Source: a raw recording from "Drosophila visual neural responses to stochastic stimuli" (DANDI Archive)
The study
The authors altered ion channel expression in single cell types of the fly's motion-detection circuit, to ask how the timing of excitatory and inhibitory inputs to the direction-selective T4 and T5 cells relates to the speed tuning of motion detection.

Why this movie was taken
It is one of many recordings of Mi1, an excitatory medulla input to T4, in control and manipulated flies; it was not chosen for what it shows and may be uneventful. A living female Drosophila melanogaster with RNAi against the calcium channel cacophony in Mi1 (Mi1_GC6f_CacRNAi) was imaged in the optic lobe by two-photon microscopy (930 nm). The single panel shows GCaMP6f in Mi1, brighter when calcium rises. Visual stimuli were used in the session, but what was shown during this clip is not stored. Stripes or uniform flicker are probably stray stimulus light. The excerpt is raw frames 7241-8020 of 11576, four averaged per frame: 195 frames, 0 to 59.69 s at the stated 13 Hz (the series header says 3 Hz, taken to be an error). Stored frames appear already motion-corrected; 66 raw frames shifted by over 8 px were moved back, so black margins and jumps can be artefacts. 1 px smoothing, fixed contrast, gamma 0.9, enlarged 2x; scale not recorded; orientation may be rotated or mirrored.

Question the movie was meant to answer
Does Mi1 fluorescence change over time in this fly during a visual-stimulus session, and if so where and with what time course?

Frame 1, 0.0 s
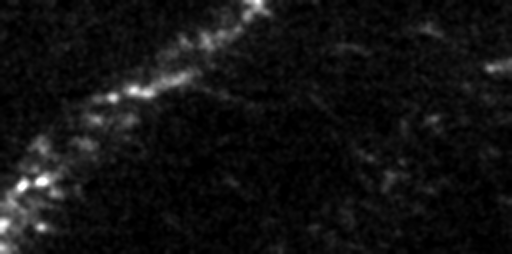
Mi1 neurons are the actors here, one per medulla column, so the array maps visual space. From other work, light increments reduce glutamate release from L1, which relieves inhibition and depolarises Mi1. Each Mi1 has arbors in medulla layers M1, M5 and M9-10, and its acetylcholine release in M10 gives T4 fast excitation, whose timing relative to other inputs shapes direction selectivity and speed tuning. Cacophony is the pore-forming subunit of a presynaptic voltage-gated calcium channel. Knocking it down in Mi1 should weaken or reshape depolarisation-driven calcium entry and perhaps transmitter release, though RNAi is rarely complete and other channels can remain. GCaMP6f reports calcium rather than voltage, and smooths fast events.

At this moment calcium-dependent signal is concentrated in an oblique band of separate puncta and short segments, probably Mi1 arbors or terminals lined up in neighbouring columns of a medulla layer. Paired bright spots in the lower part of the band stand beside much fainter neighbours, while thin, weak processes and scattered spots lie beyond it. Those differences could reflect calcium, indicator expression or how each neurite crosses the focal plane. One frame therefore gives a spatial baseline; only later changes can show whether these cells are responding.

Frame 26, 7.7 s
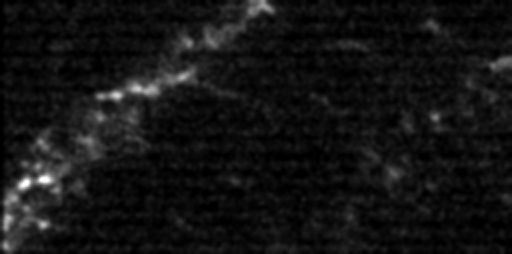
The Mi1 arbors share a modest fall in calcium signal during this interval. Signal across the mid- and upper-band is highest near 3.1 s and averages roughly 10-15% lower after about 5 s; upper-band arbors fall most, while the bright lower arbor changes little. The same puncta stay brightest throughout, including the pair in the lower band, and no wave passes from column to column. Such persistent differences between puncta probably reflect indicator content and how each arbor crosses the plane.

The fall follows the appearance of faint stripes at about 4.3 s, so a change of stimulus light may have lowered Mi1 calcium. In other work Mi1 rises when light comes on (PMC6845231) and loses calcium when L1 inhibits it (PMC6079023), but the stripes do not say whether the fly saw light or dark. A single fall could also come from tissue moving in depth. If it is calcium, some light-dependent entry survives the cacophony knockdown; its size cannot be judged without a control.

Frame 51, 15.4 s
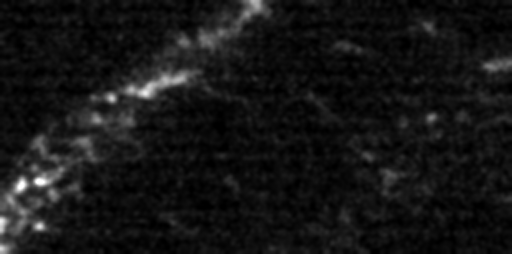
Mi1 arbors brighten together as the stripes end at about 9.5 s. Mid- and upper-band signal rises within a frame or two, from about its median level to a fifth above it by 9.8 s, stays raised to about 14 s and has begun to fall by 15.4 s, after the stripes return at 14.5 s. The upper-band arbors and the segment's upper end gain most, turning a beaded row into a nearly continuous segment; the bright lower arbor also gains, less strongly.

A shared rise in many columns just when the stimulus light changes is what common visual drive would produce, and it mirrors the fall that followed the stripes' first appearance. Stray light is an unlikely cause, because the background between neurites hardly differs between the two states. Movement in depth still shapes detail: a thin neurite beyond the band comes into view at 8.9 s and then breaks up. Some stimulus-linked calcium entry therefore probably persists despite cacophony knockdown, although one cycle is weak evidence.

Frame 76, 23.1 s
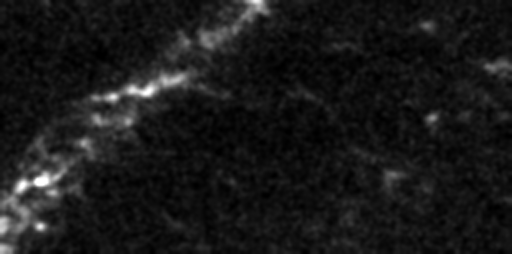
The Mi1 array repeats its response to the stimulus cycle: calcium signal falls while stripes are present, to about 17.8-19.7 s, then rises across the array once they end at about 19.4 s. By 22.2-23.1 s the mid- and upper-band are about a quarter above that trough, and the brightest lower arbor gains nearly half. Rise and fall have now each recurred after about 10 s, so a visual response in many columns explains them better than random movement. In other work Mi1 is imaged with alternating 5 s full-field flashes (PMC6845231), which would give the same period, although this stimulus is not recorded.

The rise builds over two to three seconds instead of peaking at once. GCaMP6f is faster than that, so Mi1 calcium itself probably climbs slowly. The brightest arbor's partner seems to drop at 21.8 s, but it lies in a strip that a large motion correction partly blanks, so this is masking and not an opposite response. Calcium entry clearly survives in Mi1; how much cacophony knockdown removed is untested.

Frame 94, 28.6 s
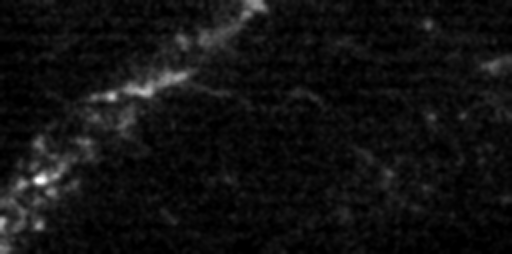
The Mi1 array loses calcium signal as the stripes return at about 24.6 s, a third shared fall at the same phase of the stimulus. The decline begins at about 23.7 s, slightly before the stripes are obvious, and mid- and upper-band signal is about a fifth to a quarter below its 23.1 s level by 27.4-28.6 s. Many distant spots fade too, as expected if they are other Mi1 neurites driven by the same light.

Mi1 depolarises with light and can hyperpolarise with darkening, so this half of the cycle is probably its less excited state; the stripes do not reveal the brightness the fly saw. The thin arched neurite beyond the band becomes clearer at 27.7-28.6 s, so some movement in depth continues alongside the calcium fall. In the lower pair, the farther arbor's drops at 24.0 and 28.6 s come with partly blanked motion-corrected frames and do not show silencing of one column. Its neighbour stays brightest throughout, though it too is dimmer than at 23.1 s.

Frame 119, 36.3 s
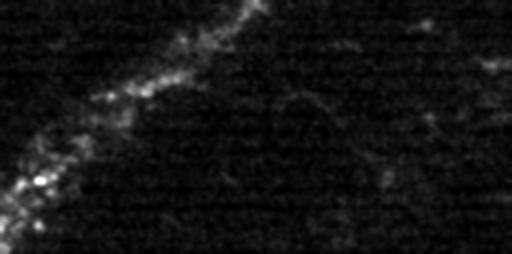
The Mi1 array completes another cycle: calcium signal rises after the stripes end at about 29.5 s, stays raised from 30.8 s to about 35.1 s, and drops by 36.3 s, after the stripes return at about 34.5 s. The gain averages close to a fifth over the preceding trough in the mid-band, and the smaller arbors along the band and the brightest lower arbor share it. This is the third rise, again about 10 s after the one before, which strengthens the reading of a weak, stimulus-locked response in many columns. The repeated gain also shows that depolarisation still brings calcium into Mi1 despite the cacophony RNAi.

The farther arbor of the lower pair drops sharply at 31.1 s, when its position is partly blanked by a large motion correction, so that fall says nothing about its calcium. Its rises at 29.8 and 32.0-33.2 s fit the shared increase. The thin neurite beside the pair is most continuous at 29.8, 32.6 and 35.1 s, which could reflect shared activity or focus.

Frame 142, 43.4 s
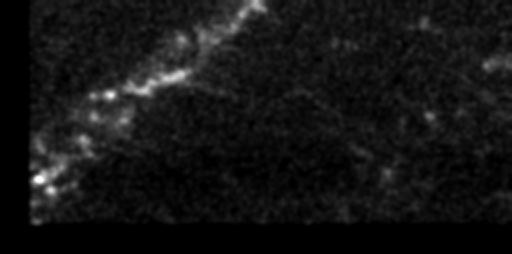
Mi1 arbors fall and rise once more with the stimulus cycle. Mid- and upper-band signal sinks through the striped period to its lowest at about 39.4 s, then recovers after the stripes end at about 39.6 s and is well above that trough at 42.2-43.4 s. The mid-band segment and its lower bead gain most, the bead peaking at 42.2 s, and upper-band arbors and distant spots rise with them. The brightest lower arbor changes little, so columns do not all share the response equally.

This fourth rise makes chance movement an unlikely explanation for the whole pattern. The background lift at 43.4 s is far too small to add the signal seen in the arbors. Some detail still depends on focus, such as the fine process at the segment's upper end, visible at 37.5 s and again from 40.9 s. At 43.4 s a motion-correction margin hides the farther lower arbor, so its absence is not a calcium fall. Calcium entry that resists or escapes cacophony knockdown is still available to these cells.

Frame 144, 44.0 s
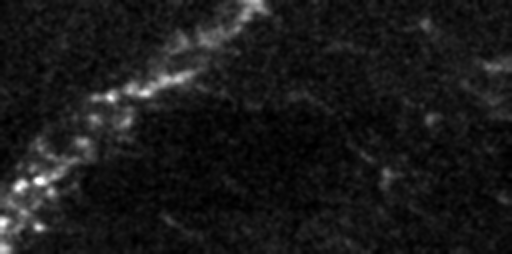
Mi1 calcium holds near the top of its cycle in this 0.6 s. Signal across the mid- and upper-band stays about 15% above its median level from 43.4 to 44.0 s, with no decay yet, so the shared rise that began after the stripes ended is sustained for some seconds. GCaMP6f loses signal faster than this when calcium drops, so Mi1 calcium itself probably stays raised.

The most obvious change, the farther lower arbor coming back into view, is not activation. At 43.7 s its part of the field is still partly blanked by the motion correction and reads correspondingly weak, and by 44.0 s it is whole and bright beside its steady neighbour. The arched neurite beyond the band fades at 43.7 s and returns sharper at 44.0 s, with another fine process below it, so the tissue is also settling back into focus.

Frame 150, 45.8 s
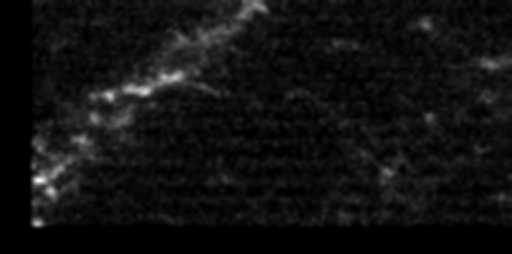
Mi1 arbors lose signal together as the stripes return at about 44.4 s. Mid- and upper-band signal drops by about a fifth between 44.0 and 44.6 s and stays low to 45.8 s, and the brightest lower arbor dims as well. The fall arrives within about a second of the light change, at the same phase as earlier ones, so calcium in many Mi1 columns is probably decaying after the shared rise. The speed suits GCaMP6f decay once drive is withdrawn.

The farther lower arbor is lost to view, not silenced. It is bright at 44.0-44.3 s and weaker at 45.2 s, when part of the averaged frame is blanked, then the dark margin of a large motion correction covers its position at 45.5-45.8 s. A thin process at the segment's upper end is clearest at 45.8 s, while the arched neurite, nearly continuous at 45.2 s, fades. Opposite changes in these separate neurites probably reflect tissue moving through focus on top of the shared fall.

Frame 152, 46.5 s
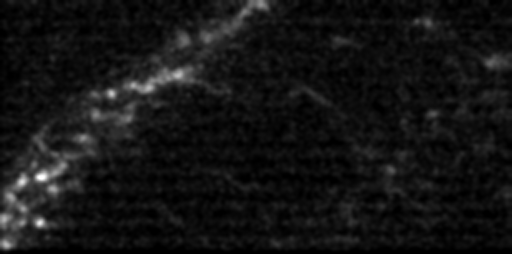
The farther lower Mi1 arbor returns with the field edge and is already bright at 46.2 s, supporting the view that masking, not a fall in calcium, removed it at 45.5-45.8 s. Its neighbour stays bright throughout, so the array again shows no shared calcium rise.

Between 46.2 and 46.5 s, hazy signal at the lower end of the band resolves into separate puncta, and a fine branched process above the pair sharpens. These are probably small varicosities and neurites of neighbouring Mi1 cells. Local calcium entry could brighten some of them, but the arched neurite and a faint process below it become clearer too, while the mid-band segment is somewhat dimmer and more beaded than at 45.8 s. Such mixed changes across separate neurites fit tissue settling into a slightly different focal plane better than a visual response. The dimmer mid-band could include some calcium decay, but 0.7 s is too short to show it.

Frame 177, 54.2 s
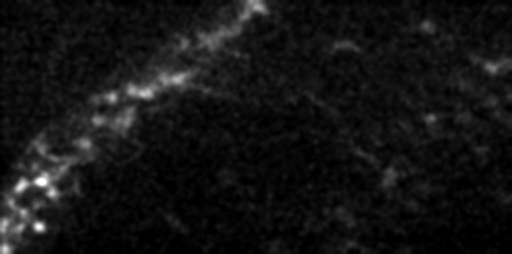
Mi1 arbors go through another stimulus cycle, and this time the lower arbors respond most. Shared signal is lowest at about 47.7 s, recovers as the stripes end at about 49.5 s, stands out at 51.7 s and remains raised to 53.5 s. The brightest lower arbor climbs by about half from trough to peak and a smaller arbor beside it by more, while the mid- and upper-band gain less; by 54.2 s the lower arbor has fallen part of the way back. The increase lasts about three to four seconds and so is not a brief flicker.

This is the fifth rise about 10 s after the one before, which points to common drive from the visual stimulus with calcium entry surviving the cacophony knockdown. The background also flickers, lifting at 52.9-53.2 s, but by too little to account for the arbors. The dark margin and softened distant spots at 52.9 s show movement, which affects detail. The strongest columns differ from those of the earlier rises, perhaps because the tissue sits at another depth or because drive differs between columns.

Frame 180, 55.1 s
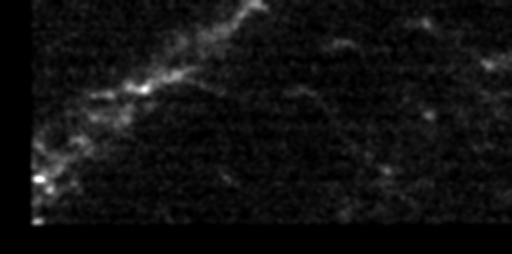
Mi1 signal starts to fall again as the stripes return at about 54.5 s. Mid- and upper-band arbors are about a tenth dimmer by 55.1 s than at 54.2 s, though frame-to-frame noise is of similar size, so only the agreement with earlier cycles makes calcium decay the likely cause. The brightest lower arbor keeps most of its signal, and the mid-band's beads merge into a thinner, smoother segment with one strong bead by 55.1 s.

The isolated bright arbor at the lowest end of the band holds until 54.8 s and is then clipped by a motion-correction margin, which also hides the brightest arbor's partner, so their loss is not a calcium fall. Tissue movement probably explains the finer changes: the branched process above the lower arbors and a thin distant neurite are both clear at 54.2 s, blurred or faint at 54.5 s and clear again at 54.8 s, as if rocking through focus together.

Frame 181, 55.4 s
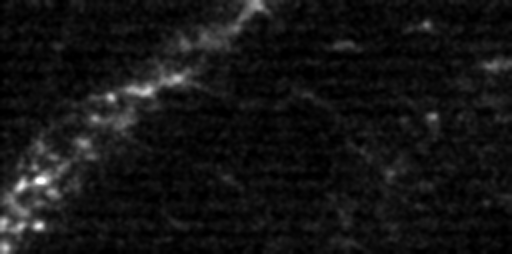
The Mi1 array shows no new shared calcium rise in this 0.3 s. The lowest columns come back into view as the motion-correction margin clears, and the isolated arbor at the lowest end of the band, clipped at 55.1 s, is whole and bright again. The brightest arbor's partner, plus a cluster of puncta at the band's lower end, was hidden before, so their appearance cannot count as activation.

Among arbors visible in both frames, changes are mixed. The brightest lower arbor holds, hazy signal around it sharpens into separate puncta, and the mid-band's strong bead dims as a smaller bead separates at the segment's lower end. The fine process at its upper end and part of the arched neurite also fade. Tissue settling at a new depth probably explains this, as at 46.2-46.5 s. Some calcium decay in the mid-band bead is possible, since the stripes that accompany the low half of the cycle are present, but the steady lower arbor shows that any fall is not yet uniform.

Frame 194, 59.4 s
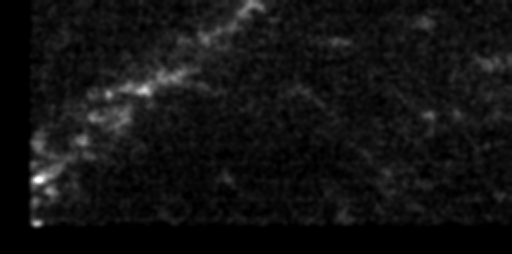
Mi1 arbors settle into the low half of the stimulus cycle. Across the mid- and upper-band, signal slips about 15% between 55.4 and 57.2 s and stays flat and low to 59.4 s, while the stripes last to about 59 s. This repeats the fall seen with each earlier striped period, so it probably reflects reduced Mi1 calcium; a slow decline over the minute, from focus drift or bleaching, adds to it. The brightest lower arbor dims less.

The arbor beside the brightest one weakens at 56.0 and 57.2 s, recovers in part at 56.6 and 58.2-58.8 s, then disappears at 59.4 s. Those dips are masking: at 57.2 s the loss has a straight edge cutting across the tissue, and at 59.4 s a full margin covers the columns and clips the isolated arbor at the lowest end. From 57.2 s, a row of beads running from the brightest arbor into the band looks like one continuous neurite. The brightest arbor does not gain in step, so a small tilt or depth change probably aligns the neurite with the optical section.

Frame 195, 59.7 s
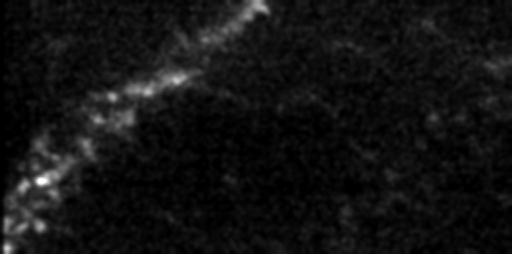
The Mi1 array may be starting another rise as the clip ends. Between 59.4 and 59.7 s, as the stripes fade, mid- and upper-band signal gains nearly a fifth, most strongly toward the segment's upper end, and smaller arbors and the brightest lower one brighten too. Earlier rises began just as abruptly at this phase, but one frame cannot separate calcium from tissue settling: distant spots and part of the arched neurite soften at the same time. The arbor beside the brightest one and the puncta near the lowest arbor return as the margin clears, so they were hidden, not silent.

Over the minute, Mi1 calcium signal rose in each stripe-free half of a 10 s cycle and fell in each striped half, by about a fifth peak to trough, on top of movement and a slow decline. Mi1 in this fly was therefore visually responsive. Without matched control flies and stimulus records, the movie does not show what cacophony knockdown did to the size or timing of that response.

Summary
Mi1 neurons, one per medulla column, carry brightening signals to T4. From other work, light relieves L1's glutamatergic inhibition, with GABA also contributing (PMC6845231), Mi1 depolarises, and calcium entry supports acetylcholine release. Cacophony RNAi should reduce part of that entry, though probably not all.

In this fly the spatial pattern was steady, with the mid-band segment and one lower arbor bright from 0 to 59.7 s, but signal across the array rose and fell on a 10 s cycle. It was high at 0-4, 10-14, 20-24, 30-35, 40-44 and 50-54 s and low between, with a possible new rise at 59.7 s. The high halves had no stripes and the low halves did (about 4.3-9.5, 14.5-19.4, 24.6-29.5, 34.5-39.6, 44.4-49.5 and 54.5-59.4 s). The swing was about a fifth of the mean, over a slow decline. A lower arbor's partner dropped repeatedly (for example 21.8, 24.0, 31.1, 45.5-45.8, 55.1 and 59.4 s), but this was masking by motion-correction margins. I saw no wave from column to column.

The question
Yes. Mi1 fluorescence changes over time, locked to the stimulus-light cycle, across nearly the whole band of arbors and many distant spots; the lowest few arbors follow weakly or not at all. Signal begins to rise within a frame or two of the stripes ending, climbs for about 3-4 s, and falls around the time they return. Stray light does not explain it: background hardly changes, and the swing is larger in brighter arbors, as a proportional change in GCaMP6f signal would be. Movement and focus alter individual neurites without following this cycle. The 10 s period would fit alternating 5 s full-field flashes as used for Mi1 elsewhere (PMC6845231), but the stimulus is not stored, and the stripes do not reveal whether the fly saw light or dark.

A 10 s cycle also appears in control flies and in other cacophony-knockdown flies. The swing here, about 10% either side of the mean, is far smaller than in one control (about 60%) but similar to another (about 12%), while two other knockdown flies gave about 28% and 15%. Mi1 is visually responsive, but these few flies, in different planes, cannot isolate the cacophony effect.

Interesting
First, calcium signal climbs over about 3-4 s, although other work reports an early Mi1 peak decaying to a plateau within 2 s of light onset (PMC6845231). Knockdown could slow calcium entry, but one control fly also climbs slowly, so a different stimulus or plane is as likely. I am confident of the slow rise, not its cause. Recorded stimulus timing, with matched layers in knockdown and control flies, would test it.

Second, three of the distant spots peak about a second later than the band (around 4.3-4.8 s into each cycle, against about 3 s). They could be neurites in another medulla layer with slower calcium, or noise from weak signals. My confidence is low to moderate. Imaging both layers at full frame rate with a red reference channel would decide.

Third, a thin process leaves the upper end of the mid-band segment, and an arched neurite lies between it and the distant puncta (28.6, 44.0, 55.1 s). Together they could be Mi1 axons linking two medulla layers, as thin neurites between two bands suggest in control flies, or separate cells' neurites. My confidence in continuity is moderate to low. Sparse labelling with volume imaging would trace them, and comparing both ends could show whether cacophony loss affects particular compartments.

